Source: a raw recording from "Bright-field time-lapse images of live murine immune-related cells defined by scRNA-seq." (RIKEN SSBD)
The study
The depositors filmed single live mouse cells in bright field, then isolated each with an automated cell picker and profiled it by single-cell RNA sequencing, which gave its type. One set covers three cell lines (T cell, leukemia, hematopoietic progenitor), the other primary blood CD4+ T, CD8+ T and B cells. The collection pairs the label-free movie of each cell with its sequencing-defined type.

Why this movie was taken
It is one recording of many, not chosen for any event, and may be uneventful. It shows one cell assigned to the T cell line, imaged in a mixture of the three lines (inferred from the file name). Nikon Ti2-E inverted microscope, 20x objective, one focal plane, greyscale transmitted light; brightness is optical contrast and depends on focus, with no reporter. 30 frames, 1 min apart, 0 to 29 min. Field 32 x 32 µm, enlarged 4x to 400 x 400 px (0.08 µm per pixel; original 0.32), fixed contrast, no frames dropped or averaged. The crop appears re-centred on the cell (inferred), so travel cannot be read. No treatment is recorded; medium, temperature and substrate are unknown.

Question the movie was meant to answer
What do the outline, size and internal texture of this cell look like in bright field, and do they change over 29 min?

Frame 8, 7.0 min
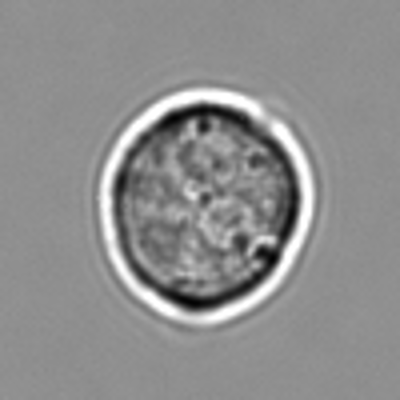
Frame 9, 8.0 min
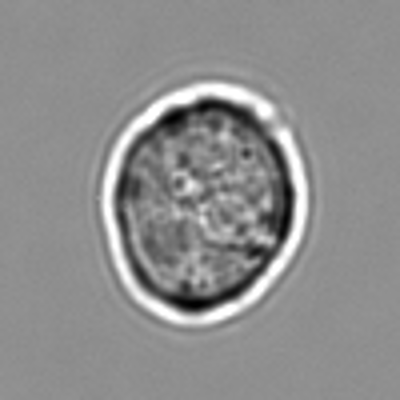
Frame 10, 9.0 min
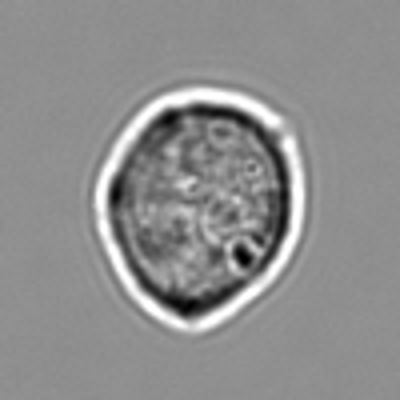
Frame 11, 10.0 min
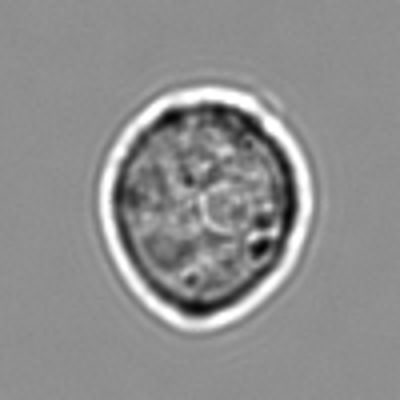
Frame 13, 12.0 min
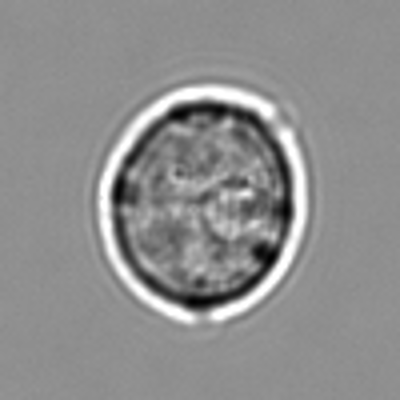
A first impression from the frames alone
The compartment has the opposite contrast to the cell body and the dense granules, which may mark it as lower in refractive index than the cytoplasm. Seen: when the compartment is clearly outlined (13-14, 17-18 and 21-24 min; frames 14-15, 18-19, 22-25), it is pale inside or at its rim with a thin dark surround. At the same moments the cell edge is dark inside and bright outside, and the granules are dark with a bright surround. A fainter inner ring at 21-24 min makes it target-like. Established: in defocused bright field, objects denser and less dense than their surroundings give opposite contrast, as does an object on the other side of focus; spheres also give concentric fringes. Inference: the compartment may be a fluid-filled vacuole or large endosome, so a dense nucleolus becomes less likely. The notes judged it only by size and persistence and did not use contrast polarity. Its depth is unknown, so this remains suggestive.

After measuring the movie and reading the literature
Pale ring in T cell: vacuole or out-of-focus?
In one T cell a 4-micrometre round body looks pale where the cell's edge looks dark, which fits a watery vacuole, but simulation shows that a dense body about 2 micrometres on the other side of focus would look almost the same.

The tests that would settle this, a z-stack or a measured refractive index, cannot be run on single-plane movies. The test that could be run, a simulation, came out against reading density from contrast alone.

One T-line cell holds a round body about 4 µm across, beside a cluster of granules. The cell is dark just inside its edge and bright outside; the body is bright inside its edge and dark outside. The first reader proposed that it is less dense than cytoplasm, probably a vacuole rather than a nucleolus.

Seen: the pale ring with a dark surround is present in 14 of 14 frames (13-26), scoring 35-74 against a control mean of 22 and maximum of 35. Against a harsher unseeded search, which reaches 54 elsewhere, 7 of 14 frames stand out. Before frame 13 the ring is not established. The cell edge has the reverse order. The granule comparison is weaker than stated: 8 of 13 hand-picked granules were dark and 5 bright, and the three dark ones measured at frames 22-25 lacked a bright surround. A sibling T-line cell has a similar ring, above control in 12 of 16 selected frames; the other three gradable movies show no clear one.

Untested: density and identity. A simulated light sphere fits the ring at r = 0.985 and a dense sphere at r = 0.973. A light sphere 2.5 µm on one side of focus and a dense one 2 µm on the other give practically the same profile. So contrast does not make a nucleolus unlikely by itself. Geometry leans toward low density: the cell edge puts focus off the equator, where a light sphere fits at ordinary depths and a dense one at fewer, mostly toward one surface. But no single condenser setting matched ring and edge together, and the model cell is a homogeneous ellipsoid without a nucleus. I put low density at about 58%.

The body's shifts oppose those of texture in the other half (r = -0.89), suggesting turning contents; this does not separate vacuole from nucleolus.

Enlargement of the original pixels could not make rings this large, though it could make the faint inner one (inference). Score-based alignment sharpens the averages, but single frames show the ring.

The nearest paper opened, PMC10669708, measured low-index vacuoles in cancer cells. Dense nucleoli and T-cell macropinosomes, quoted at up to 1 µm, are also known. The record does not mention this body and the source paper was not found. What remains is an ordinary structure with ambiguous optics.

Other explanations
1. Dense sphere (nucleolus or other condensate) on the far side of focus, about 34%. For: r = 0.973; in a check, with focus at -2.5, dn -0.015 at z = 0 and dn +0.015 at z = -4.5 give profiles equal within 1-2%; nucleoli are denser than nucleoplasm in HeLa (1.363 against 1.349) and detectable in Jurkat T cells. Against: it needs a narrower set of depths, mostly toward one cell surface, kept for 14 frames.
2. Thin dense shell (multilamellar body, autophagosome), about 5%. Simulated shells give the observed polarity near or below focus (z -3 and -4.5); not fitted formally.
3. Chance texture, under 2% for the whole series: controls in a check, although single frames (for example 17 and 21) would not stand alone.
4. Processing, under 2%. Bicubic 4x enlargement can ring by about one original pixel (0.32 µm); the bright ring (5 original pixels) and dark ring (7.5) are too large for this (inference, not run on raw files), but the inner ring is not. Re-centring shifts the whole frame and cannot draw a ring. My own averaging picked centres by ring score, which sharpens any ring; random positions treated the same way gave smaller swings in the sibling, but this profile control was not run on the main movie. Single frames show the ring without averaging.
Motion does not decide: the compartment's vertical shift anticorrelates with texture in the other half (r = -0.89, 14 frames), as in-plane turning would give for a nuclear or a cytoplasmic body.

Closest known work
Nearest opened: PMC10669708: large vacuoles in MCF7 cells measured by tomography, density below cytoplasm and comparable to medium. Same: low-index large vacuole seen label-free. Differs: much larger, engulfment-derived, senescent cancer cells, and the index was measured. Left as new: at most a pale body of similar kind in 2 T-line cells, with its index unmeasured.
PMC6679011 (opened): HeLa nucleoli 1.363 against 1.349; supports the premise that a nucleolus would be dense, in another cell type.
PMC11169520 (opened): nucleoli detected label-free in suspension cells including Jurkat; also states that ordinary bright field does not yield quantitative optical thickness.
PMC6954116 (opened): mouse T cells make macropinosomes, quoted at 0.2-1 µm; a 4 µm body would be unusually large.
PMC9630563 (opened): review giving 0.2-10 µm for macropinosomes and noting T cells.
PMC6922317 (opened): label-free endocytic structures and multi-organelle spinning by tomography; resembles the apparent turning here.
PMC9160286 (abstract only): recovers index from defocus intensity using z-scanning; this movie has none.

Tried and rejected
The first sibling ring search masked out whole low-contrast cells and returned zeros; redone with a convex-hull mask. The automated granule detector found almost nothing even where granules are obvious, so it is not used; hand-seeded profiles replaced it, some of them near the rim (frames 16, 22-25) where rim shading adds. Independent motion as proof against a nuclear body was dropped, since shifts are anticorrelated as in-plane turning would give. Exact focus could not be fixed: edge spacing and ratio depend on the assumed condenser aperture, and display clipping of the halo biases the ratio. An earlier reading that low index was clearly favoured (65%) was lowered because ring and edge were not fitted by one aperture.

